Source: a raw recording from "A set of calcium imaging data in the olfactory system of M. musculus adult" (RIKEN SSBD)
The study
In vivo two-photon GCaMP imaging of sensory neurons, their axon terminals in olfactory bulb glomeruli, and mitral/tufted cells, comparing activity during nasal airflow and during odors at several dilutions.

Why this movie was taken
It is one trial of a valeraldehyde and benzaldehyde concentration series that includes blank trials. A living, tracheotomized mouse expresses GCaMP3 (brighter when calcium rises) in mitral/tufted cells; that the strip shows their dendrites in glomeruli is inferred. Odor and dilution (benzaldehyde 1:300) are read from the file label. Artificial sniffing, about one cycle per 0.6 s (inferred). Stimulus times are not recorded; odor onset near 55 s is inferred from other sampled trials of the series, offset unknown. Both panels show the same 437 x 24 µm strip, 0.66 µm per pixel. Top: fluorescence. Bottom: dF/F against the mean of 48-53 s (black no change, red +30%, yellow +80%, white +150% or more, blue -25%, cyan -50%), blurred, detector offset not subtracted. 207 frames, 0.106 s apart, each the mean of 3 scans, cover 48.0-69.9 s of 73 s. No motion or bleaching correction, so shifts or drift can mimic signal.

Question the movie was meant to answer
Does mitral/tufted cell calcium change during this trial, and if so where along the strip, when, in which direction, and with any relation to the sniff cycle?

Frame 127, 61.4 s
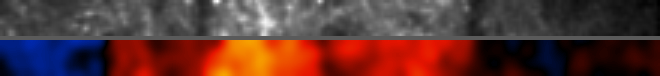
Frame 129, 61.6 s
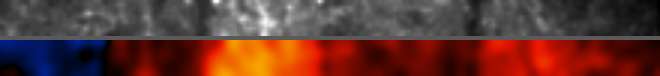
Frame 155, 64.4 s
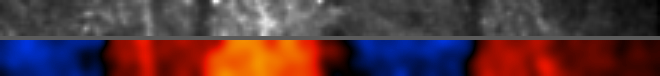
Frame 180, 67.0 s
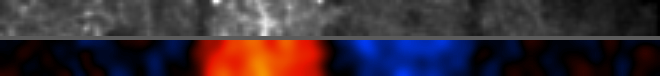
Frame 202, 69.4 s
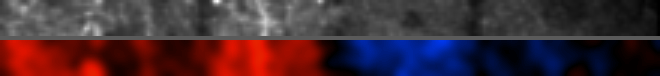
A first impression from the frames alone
Streak patch steps up near the presumed odor offset and holds a plateau for over 8 s. Seen: after a gradual climb during the odor, calcium steps from about +25-30% to +46% at 61.1-61.4 s, peaks near +60%, and at 69.9 s is still cycling with peaks near +40%. The sniff rhythm rides on top, so the cells are still firing. The plateau far outlasts GCaMP3 decay. From the earlier notes (not visible here), the step recurs with benzaldehyde at 1:2700 but not after valeraldehyde. Inference: a circuit that stays switched after the odor, through disinhibition by the quiet tuft near the second gap, a slow off response or recurrent dendritic excitation. It could act as a brief memory of the odor just gone.

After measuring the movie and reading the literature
Calcium stays high after benzaldehyde apparently ends
In one patch of one mouse's smell centre, in both of two benzaldehyde trials, nerve-cell calcium was first pushed down, climbed while the odor was still on, rose further when the odor apparently stopped and stayed high for at least 8 seconds; part of that last rise looks like release from suppression, but its cause is untested.

Untested first: odor timing was not recorded, odor duration was not varied, and nothing was blocked, so every mechanism here is inference. All data are one patch in one mouse, one trial per condition.

Seen: after benzaldehyde the streak patch stays elevated in 2 of 2 trials, 0 of 2 valeraldehyde trials and 0 of 1 blank. At 1:300 it falls to -0.21, climbs to +0.38 before 61.2 s, steps to +0.72 and is still near +0.49 at 69 s. At 1:2700 it steps from 0.10 to 0.53. Neighboring patches move oppositely across sharp borders, so drift or focus is unlikely; display scaling and averaging alter its size and blur its timing but cannot make a plateau of seconds.

Two things change the first reading. First, both odors suppress this patch, and its sniff ripple, from about 55.3 to 61.3 s in 4 of 4 odor trials; valeraldehyde also steps up at 61.2-61.3 s, +0.14 to +0.16, just to baseline. Second, benzaldehyde's excitation is already present before the step, +0.50 and +0.26 above valeraldehyde. So part of the step is plausibly release from suppression, exposing an excitation that began during the odor.

Release is not the whole story. Ramp plus valeraldehyde-sized release accounts for the step at 1:300 (excess -0.02) but leaves +0.22 at 1:2700, whatever windows or templates I used. Neighbor patch B shows a similar excess at 1:2700, and patch E rebounds at 1:300. An off-type component is therefore likely in 1 of 2 trials, as the first reader's 'slow off response' allowed.

The proposed driver, the quiet tuft near the second gap, is poorly supported: it undershoots equally in both valeraldehyde trials with no plateau. Within trials the plateau moves against that idea at 1:300 and with it at 1:2700. The sniff rhythm does not show extra firing; it matches clean air in size and phase at 1:300, though it is about 1.24 times larger at 1:2700. Lingering odor is unlikely for the tufts that shut off promptly, but retention specific to one receptor type, and trial order, are not excluded.

The source paper could not be opened; file names suggest figure 6 or S6 plots this series. The nearest paper opened, PMC8059884, already reports slow-building and slowly decaying glomerular signals; PMC4219419 reports slow and off responses in mitral cells. What is left is the sequence of suppression, climb, rise at odor end and long plateau in one patch: a new case of a known kind. Varying odor duration with an odor detector would separate release from an off response.

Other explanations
1. True off response or self-sustained circuit/dendritic excitation as the main cause of the step (about 20%; as a contributor in Bz 1:2700 it is likely). For: excess +0.22 in 1 of 2 trials; neighbor B in Bz 1:2700 goes from about -0.16 to +0.29 with no prior ramp in its raw trace and has an excess of +0.20 (0.12 to 0.24) in the first two cycles; E shows a clear off rebound in Bz 1:300 (1 of 2). Against: no excess in Bz 1:300 for C or B; C is rising seconds before odor end in 2 of 2.

2. Disinhibition by quiet tuft D (about 5%). Against: D undershoots as deeply in 2 of 2 valeraldehyde trials (-0.21 to -0.26) with no C plateau; C climbs while D is active; in Bz 1:300 C declines as D's undershoot deepens (correlation +0.60). For, against my reading: the correlation is -0.89 in Bz 1:2700, but that sign means C falls as D recovers, as this rival predicts. So the tracking test is split 1 to 1 and only the valeraldehyde comparison goes clearly against it.

3. Residual benzaldehyde in line or mucus (about 12%). For: benzaldehyde only, slow decay, no detector. Against: D, which responds at both dilutions, falls with tau about 0.4 s; E is at baseline within about 1 s in Bz 1:2700; C keeps its clean-air sniff phase. E stays active to about 65 s in Bz 1:300, which does not go against it. Receptor-specific retention is not excluded.

4. Focus, brightness or bleed-through (about 3%). Against: neighbors move oppositely; sniff amplitude unchanged in Bz 1:300, where scaling would predict about 1.6 times; repeat in a second trial. Against my reading: Bz 1:2700 amplitude is 1.24 times baseline (1.47 times expected from scaling), so this test is weaker there.

5. Valve or clock effect (under 3% for the plateau). The blank has small valve-time changes (A +0.25, B -0.15, a brief C pulse near 0.38 at 55.4 s) but no C plateau.

6. Order or state drift, since benzaldehyde trials came first: not testable with these movies.

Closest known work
Nearest opened: PMC8059884, glutamate imaging on mitral/tufted dendrites in glomeruli. It describes slow 'facilitating' rises, 'prolonged increases that returned slowly to baseline after odorant offset', and slowly increasing responses in weakly responsive glomeruli at higher concentration. Same: slow build-up and slow post-odor decay at glomerular level. Different: 2-4 s odors; in the passages I read, no early suppression followed by a rise at odor end and a plateau of over 8 s. That sequence is all that is left as new.

PMC4219419 (opened): 15 s odors; mitral cells and glomerular interneurons show slow rise and slow decay, mitral cells occasional off responses; none detected in almost 1000 eTC-odor pairs. Different: single cells, no sniff-locked analysis in the passages read.

Patterson, Lagier and Carleton 2013 (PMC3761593): tried, not in the open collection. Its title says odor representations 'persist as an odor afterimage'; likely the closest in idea, contents unchecked.

Matsumoto et al. 2009, 'Odor-induced persistent discharge of mitral cells in the mouse olfactory bulb': seen only as a citation, not opened.

PMC3610170 (opened): apparent offset responses can come from sniff bursts. Here the dominant period is 0.60 s in all five movies.

PMC5719977 (opened): only its citation of Patterson was found by my search words.

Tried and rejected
Step as pure release from suppression: fits 1 of 2 benzaldehyde trials, failed in the other. My first draft leaned on release more than this allows. Disinhibition by D: contradicted by 2 of 2 valeraldehyde trials; the within-trial tracking test is split 1 to 1. Fiber-specific signal: the whole patch rises. Brightness or gain artefact: contradicted clearly in Bz 1:300, less clearly in Bz 1:2700. Indicator decay: D falls with tau 0.22-0.44 s in the four odor trials. Lower baseline gray level in both benzaldehyde movies affects gaps and dark edge too, so looks like display scaling; not traced further. Literature search for long post-odor responses to benzaldehyde in mouse glomeruli: none found.

